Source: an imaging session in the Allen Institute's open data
# A pause that became a peak: motor cortex over 185 easy rewards

At the start of this session, two kinds of cell in a mouse's motor cortex took turns. One kind tended to stay active while the animal waited for water, then dropped away as it began to lick. The other kind was quiet during the wait and burst as the first kind paused. Half an hour later the alternation had largely gone. The cells that had filled the wait were now less active during it, and on average they rose around the reward along with the rest.

The session was meant to show something else. One neuron controlled the water spout, and the mouse was supposed to learn to drive it. But the spout arrived almost regardless of what that neuron did, and the neuron grew less active. The recording therefore shows how much cortical activity can change while a thirsty animal collects nearly free water, with no gain in performance.

## The circuit and the experiment

Layer 2/3 of motor cortex combines sensory and long-range input and passes activity to deeper output neurons and other cortical areas. Its excitatory pyramidal cells typically fire sparsely, among inhibitory interneurons of which many fire at higher rates. The layer can learn quickly. When one cell's activity is made to move a water spout, mice usually raise that cell's activity within tens of trials, while most neighbours change little (Daie and colleagues, 2026, bioRxiv preprint).

Here, 28 hand-picked cells were imaged 150 micrometres deep in the primary motor cortex of a four-month-old, water-restricted male mouse whose earlier training is unknown. About 100 seconds without any task preceded 36 minutes of trials. Each trial began with a tone. The spout then advanced from 7 millimetres away at a speed set by the fluorescence of one neuron, the conditioned cell. If it arrived within ten seconds, a lick released water. A few seconds later, once the conditioned cell was quiet, the spout withdrew.

The mouse drank on 185 of 191 completed trials. Two trials timed out. On four, including the last three, the spout arrived and the mouse did not lick. Responses below are fluorescence changes as a percentage of each cell's baseline, a slow and indirect measure of firing that includes some light from surrounding tissue. Each third of the session holds about 60 rewards.

## Two kinds of cell, changing in opposite directions

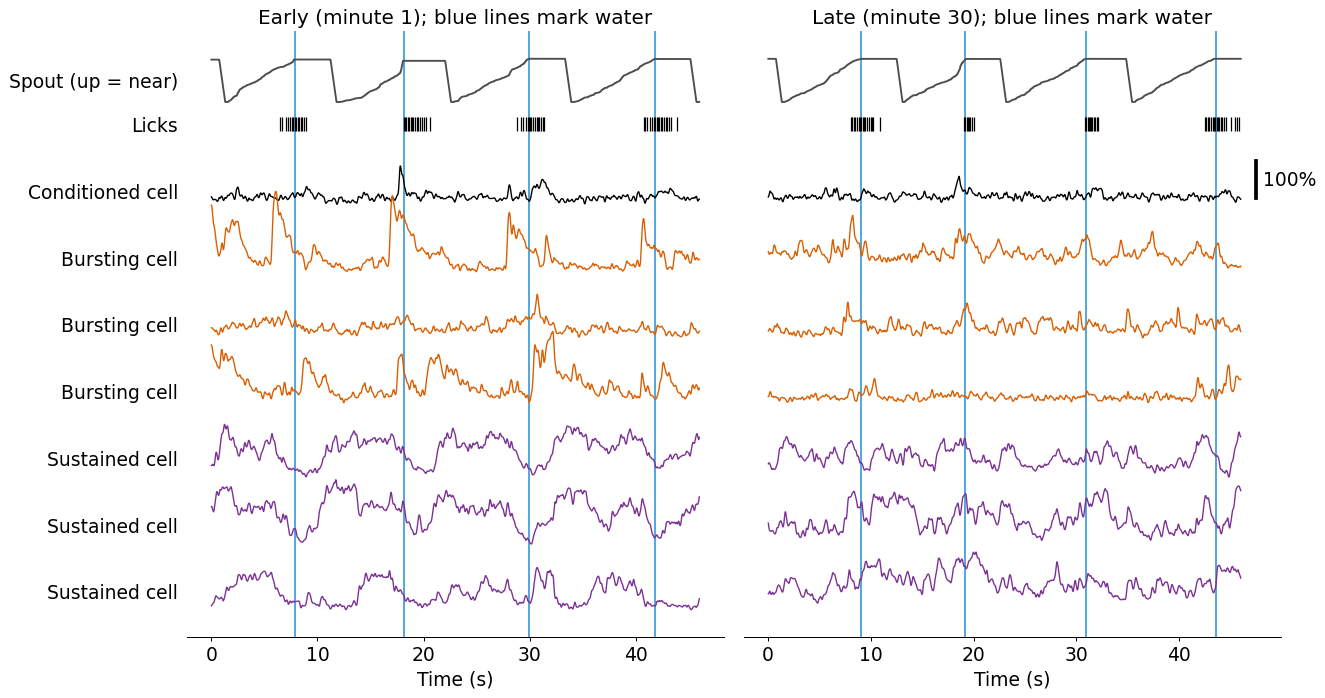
**1. Nineteen cells burst, and nine sustain their activity.** The bursting cells, including the conditioned cell, rested near a floor and made brief excursions above it. The sustained cells wandered up and down around a middle level, and the clearest of them held plateaus for seconds. The traces above show four early and four late trials from the same seven cells, including some of the clearest examples.

The division was sharp. Skewness, which measures how much a trace is dominated by rare peaks, was at most 0.6 in the sustained cells and at least 1.3 in the others. The same nine cells were the least skewed in the task-free recording, though more narrowly, so the day's trials did not create the distinction. Nearly everything in the sample followed the trial: 27 of the 28 cells varied around reward more than in any of 300 comparisons with shifted reward times. Some of the weakest modulations may come from surrounding tissue or movement.

A natural guess is that the bursting cells are pyramidal and that many sustained cells are interneurons, whose frequent spikes would merge into a smooth calcium signal. Parvalbumin and VIP interneurons do fire at high rates in layer 2/3 of mouse sensory cortex (Sachidhanandam and colleagues, 2016, Cell Reports). But no marker identified cell types here, and a faint, nearly silent cell could also fall into the sustained group.

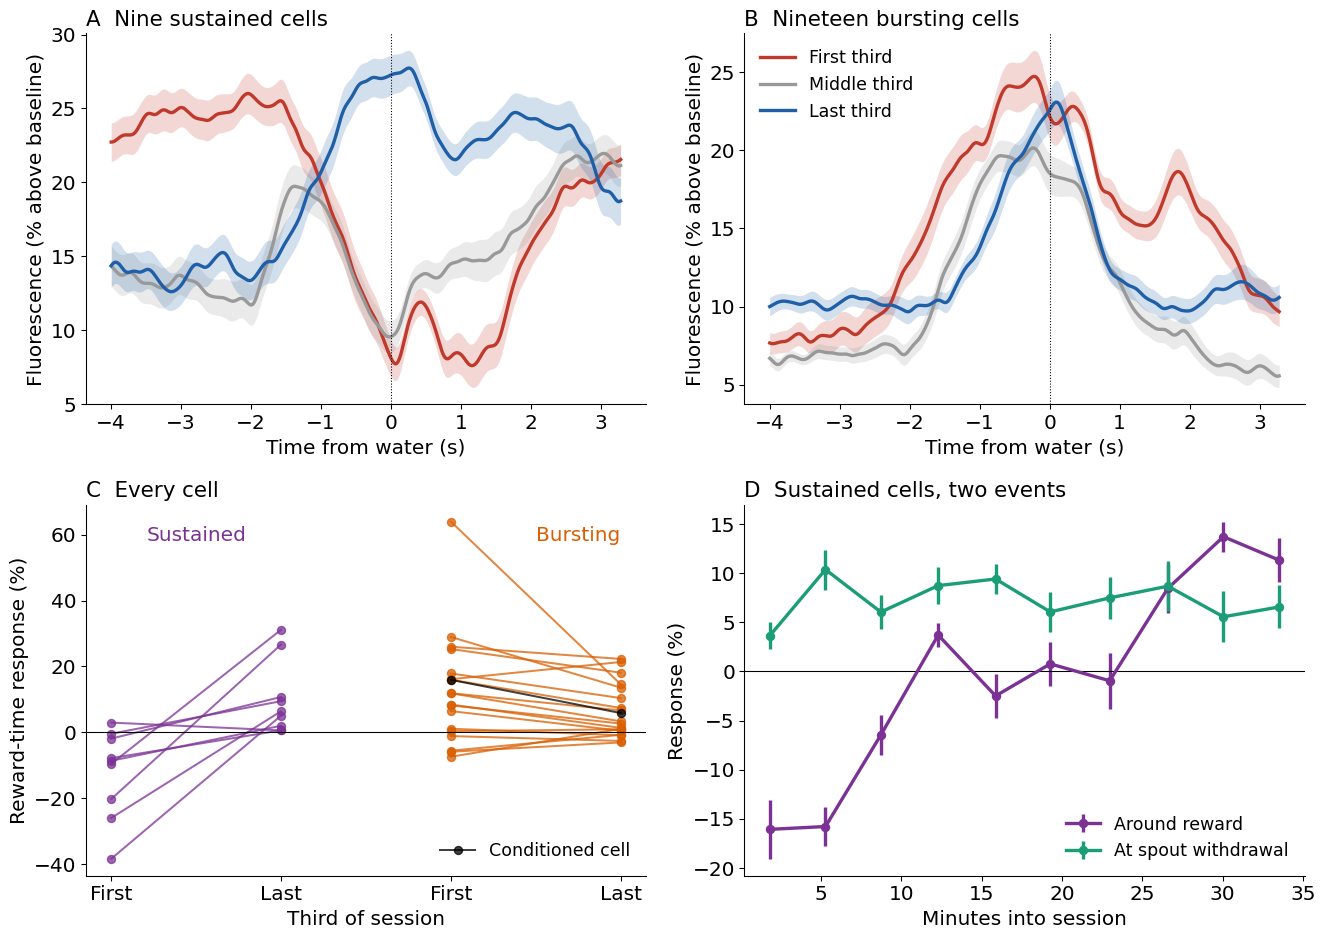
**2. The sustained cells' average response around reward reversed.** Take the period from one second before water to 1.5 seconds after, and compare it with the wait three to four seconds before water. In the first third of the session the sustained cells fell by 12% on average. In the last third they rose by 10% (panel A; shading and bars are standard errors across trials). Eight of the nine shifted significantly upward (panel C). Five had a reliable net dip early and none had one late, when four had a reliable rise. Only one reliably did both, going from −20% to +27%, although two more came close.

The bursting cells moved the other way. Their average response halved, from 12.5% to 6.5%, and 14 of the 19 declined. Their combined peak became narrower more than lower, starting later and ending sooner (panel B). The strongest early responder fell from 64% to 15%. Without it, the group still fell from 10% to 6%.

The reversal came in two steps. First the sustained cells' activity during the wait dropped, from 24% above baseline in the first third to 13% in the middle third. Lick counts held, at about 16 and 17 per reward. Then, in the last third, their activity around reward climbed from 14% to 25%. This second step came as the mouse began licking later and gave only 12 licks per reward. Yet the amount of licking does not explain the reversal. Trials with 12 to 16 licks gave −13% early and +10% late. Nor did every trace of the pause vanish, since the cell with the deepest early pause still dipped just after water.

Could the brain simply have moved? It shifted sideways by one or two micrometres during licking and drifted about eight over the session. More telling, a brief disturbance of the image around each reward faded as the response reversed. The image's match to its reference dropped by 17% around reward in the first third, 7% in the middle and 3% in the last. The early pause was twice as deep in the most disturbed moments as in calm ones, and allowing for motion and image match removed about a third of the trend. However, calm moments still showed the reversal, from −8% to +10%. Cells that brightened or dimmed over the session were no more likely to shift in either direction. Changes in focus may deepen the early pause and dim the later bursts, but they account poorly for the late rise.

The likeliest cause is a change in the animal's state and movements. The fading disturbance suggests that the mouse went for the water less forcefully as it drank. An eager mouse may also stay alert throughout the wait, while a partly sated one relaxes and rouses only when the spout is close. Cells that follow arousal or posture would then shift their activity from the wait to the reward. This is a guess, because pupil size and body movements were not available. Habituation is another candidate: over days of conditioning, pyramidal cells in motor cortex lose their reward responses, while those of VIP and somatostatin interneurons become more reliable (Lee and colleagues, 2022, eLife).

It is tempting to conclude that rising inhibition suppressed the bursting cells. Single trials do not support that. With the slow trend set aside, a larger sustained response did not go with a smaller bursting response (correlation +0.12). The two groups may be following a common input in different ways.

## The cell that controlled the spout

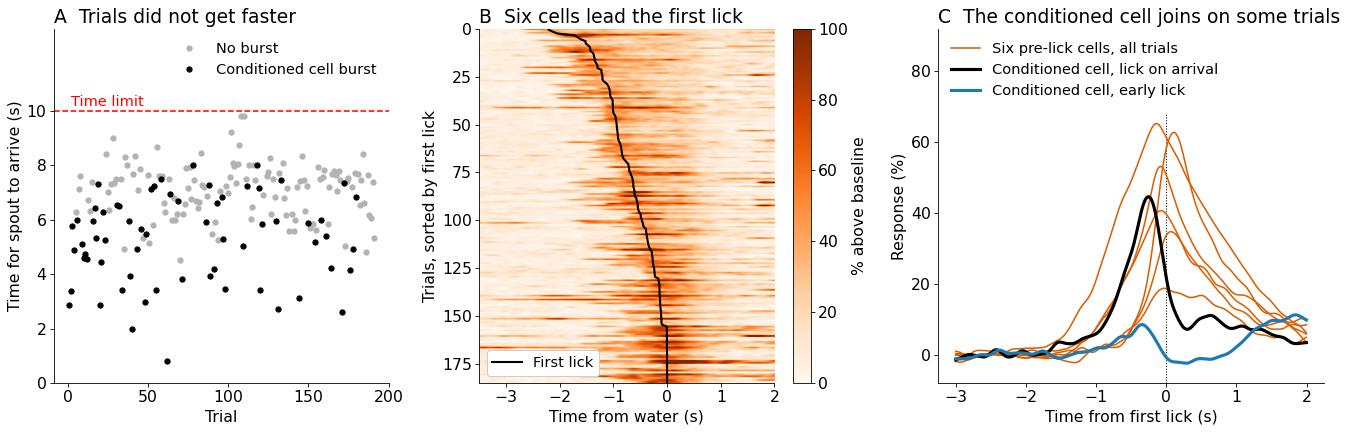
**3. The conditioned cell's bursts were hardly needed, and they became rarer.** The level at which the spout began to move lay 11% below the cell's median fluorescence. The cell was above that level 72% of the time, so its resting glow and measurement noise kept the spout creeping forward. Its distinct calcium transients supplied only about 15% of the drive. Replaying its trace through the spout's rule, with those transients replaced by quiet stretches, still brought the spout in on 97% of trials. Even the activity recorded before the task would have succeeded 98% of the time.

Bursts did buy time. When the cell rose more than 40% above baseline in the last 1.5 seconds of the approach, the median trip took 5.6 seconds, against 7.3 otherwise (panel A). Even so, such bursts occurred on 30 of the first 60 rewarded trials and only 14 of the last 60. Most other bursting cells also burst less often. The median trip barely changed, from 6.4 to 6.8 seconds, partly through a small early reduction in the spout's gain. Averaged over the session, the cell showed no response to the tone.

Reinforcement can favour an activity pattern only if the pattern changes the outcome enough to matter. A saving of under two seconds on an almost certain reward was probably too little. The near-perfect success rate is no evidence that this mouse controlled the neuron.

**4. A group of cells fires ahead of the first lick, and the conditioned cell was already tied to it.** Six other bursting cells rose strongly as the spout came near (panel B). This could reflect elapsed time, the spout's position, or the coming lick. Because trips varied in length and the mouse often started licking before arrival, these can be partly separated. On held-out trials, time since the tone explained 19% of the variance in the group's activity during the approach. Spout position explained 35%, time to water 44%, and time to the first lick 53%.

The six cells reached half their peak between 0.8 and 0.2 seconds before the tongue first touched the spout (panel C). On the four arrivals that the mouse ignored, they rose by only 9%, against 24% on nearby rewarded trials. These cells probably help prepare or accompany the act of reaching for water. That act could involve the jaw, forelimbs or posture, and the sensor would miss early licks that fell short.

The conditioned cell also rose before contact, but largely because its bursts brought the spout within reach. The spout's rule alone, started at random times, reproduced about three quarters of its peak before arrival. The cell rose by 38% before licks that came as the spout arrived, but by only 6% when licking began well ahead. The six cells rose in both cases, by 36% and 31%.

Better evidence for a tie predates the day's first reward. In the task-free period the conditioned cell already burst together with five other cells, with correlations of 0.53 to 0.72. Three of them were among the six pre-lick cells. Across the sample, the more closely a cell had followed the conditioned cell beforehand, the larger its later rise before water (rank correlation 0.65). The whole pattern of pairwise correlations also carried over into the task (0.71, against at most 0.16 for time-shifted traces). Shared input or recurrent connections may recruit these cells together whenever the mouse makes a certain movement. The conditioned cell's useful bursts may have been a by-product of that movement.

## Water, withdrawal and the previous trial

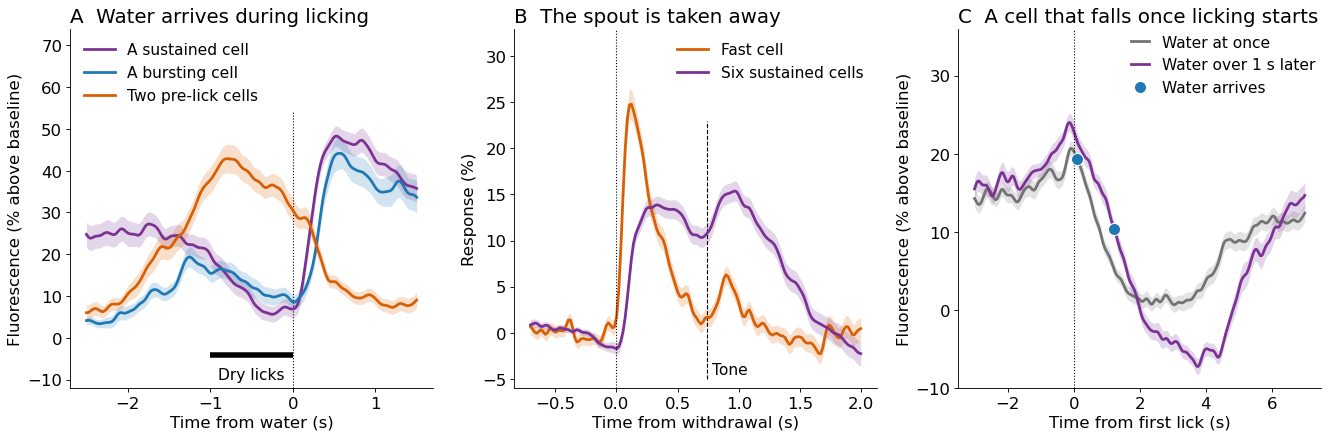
**5. Water hands activity to different cells within about a third of a second.** On 84 trials the mouse had already been licking the dry spout for more than 0.6 seconds when water came. These trials separate the arrival of water from the start of licking (panel A). One sustained cell jumped by 38%, reaching half its peak in 0.22 seconds, and it rose on 98% of those trials. About half of that jump was recovery from a dip during the dry licks. Two bursting cells followed at about 0.33 seconds, rising by 25% and 19%. Those two share some light and may be a single neuron. Two more sustained cells rose by 19% and 13%, and the conditioned cell by 12%. Meanwhile two pre-lick cells, already past their peak, fell by 17% and 21%, faster than when the spout stayed dry.

Licking sped up only modestly, from about six to eight contacts a second. When the spout arrived but was ignored, the three most water-responsive cells did not rise (−5%, against +20% on nearby rewarded trials). The circuit thus distinguishes trying for water from getting it. Reward rapidly recruits VIP interneurons across the cortex (Szadai and colleagues, 2022, eLife), which makes that one possible identity for these sustained cells. The valve's click, the spout stopping, the feel of water and the change to swallowing are all possible triggers, so these responses need not signal value.

**6. The spout's departure drives most sustained cells, and this response lasts all session.** The spout withdrew a median of 3.6 seconds after water, usually well after licking had ended. Nine cells responded with a significant rise: six of the nine sustained cells, but only three of the 19 bursting cells. Five of those six sustained cells reached half their peak in about 0.12 seconds (panel B). The tone came 0.7 seconds later, as the spout began its next approach. It added a rise in only three sustained cells and, briefly, one bursting cell, but it was predictable and overlapped the withdrawal response.

The sustained group's withdrawal response was 7% in the first third, 8% in the middle and 7% in the last (panel D of the second figure). So the same group whose reward response reversed kept answering another event just as before. This is further evidence against a simple loss of the cells from focus, and it suggests that one input to them changed while another held steady.

The fastest cell was one of the pre-lick cells. It reached half its peak roughly 50 milliseconds after the spout began to leave, peaked at 25%, and rose on 88% of withdrawals. It responded just as well on the 171 withdrawals with no licking nearby. Such speed suggests sensory input, perhaps from the whiskers or the sound of the motor, although a quick startle could also produce it. This one neuron marks both the mouse's move toward the spout and the spout's move away from the mouse.

**7. Two unusual cells hold a state for longer than the event that surrounds it.** One sustained cell sat 18% above baseline during the approach, peaked at the first lick and then fell to about baseline, with a drop on 178 of 185 rewards (panel C). The fall did not wait for water, although prompt water hastened it. On the 44 trials with more than a second of dry licking, the cell had already dropped from 22% to 12% when water came. It remained low until about three seconds after water, even on trials where licking had stopped more than a second earlier. Withdrawal of the spout pushed it back up, although after long waits it had already recovered about halfway on its own. On the four ignored arrivals it showed no net fall from its waiting level. The cell could follow a readiness or a posture that ends once the tongue reaches the spout. Whatever lowers it outlasts the licking.

The other cell carried over from trial to trial. It was a pre-lick cell that burst around 65% of rewards if it had burst around the previous one, and around only 27% if it had not. Its activity on neighbouring trials correlated at 0.52 beyond the session's slow trend, and that relation was gone after four trials, about 45 seconds. Runs of a particular movement or posture are a plausible cause.

No other cell's carry-over exceeded about 0.3. No cell's activity around reward depended detectably on the previous trial's duration or number of licks. Nor, beyond the slow trend, did a burst of the conditioned cell followed by water detectably raise the chance of another on the next trial.

## What this session adds

These are selected cells in one mouse on one day, so the fractions describe this sample only. Within it, some features held: the division into bursting and sustained cells, much of the pattern of which cells fire together, and the quick response to the departing spout. What changed was how activity was divided between waiting and drinking, and it changed enough to reverse the average response of a whole group of cells.

In a session where the mouse had improved, such a reversal could easily have been credited to learning the task. Here it happened without improvement, as the mouse's way of drinking changed. A group of motor cortex cells described as suppressed around reward in the first ten minutes could be described, just as accurately, as excited in the last ten.

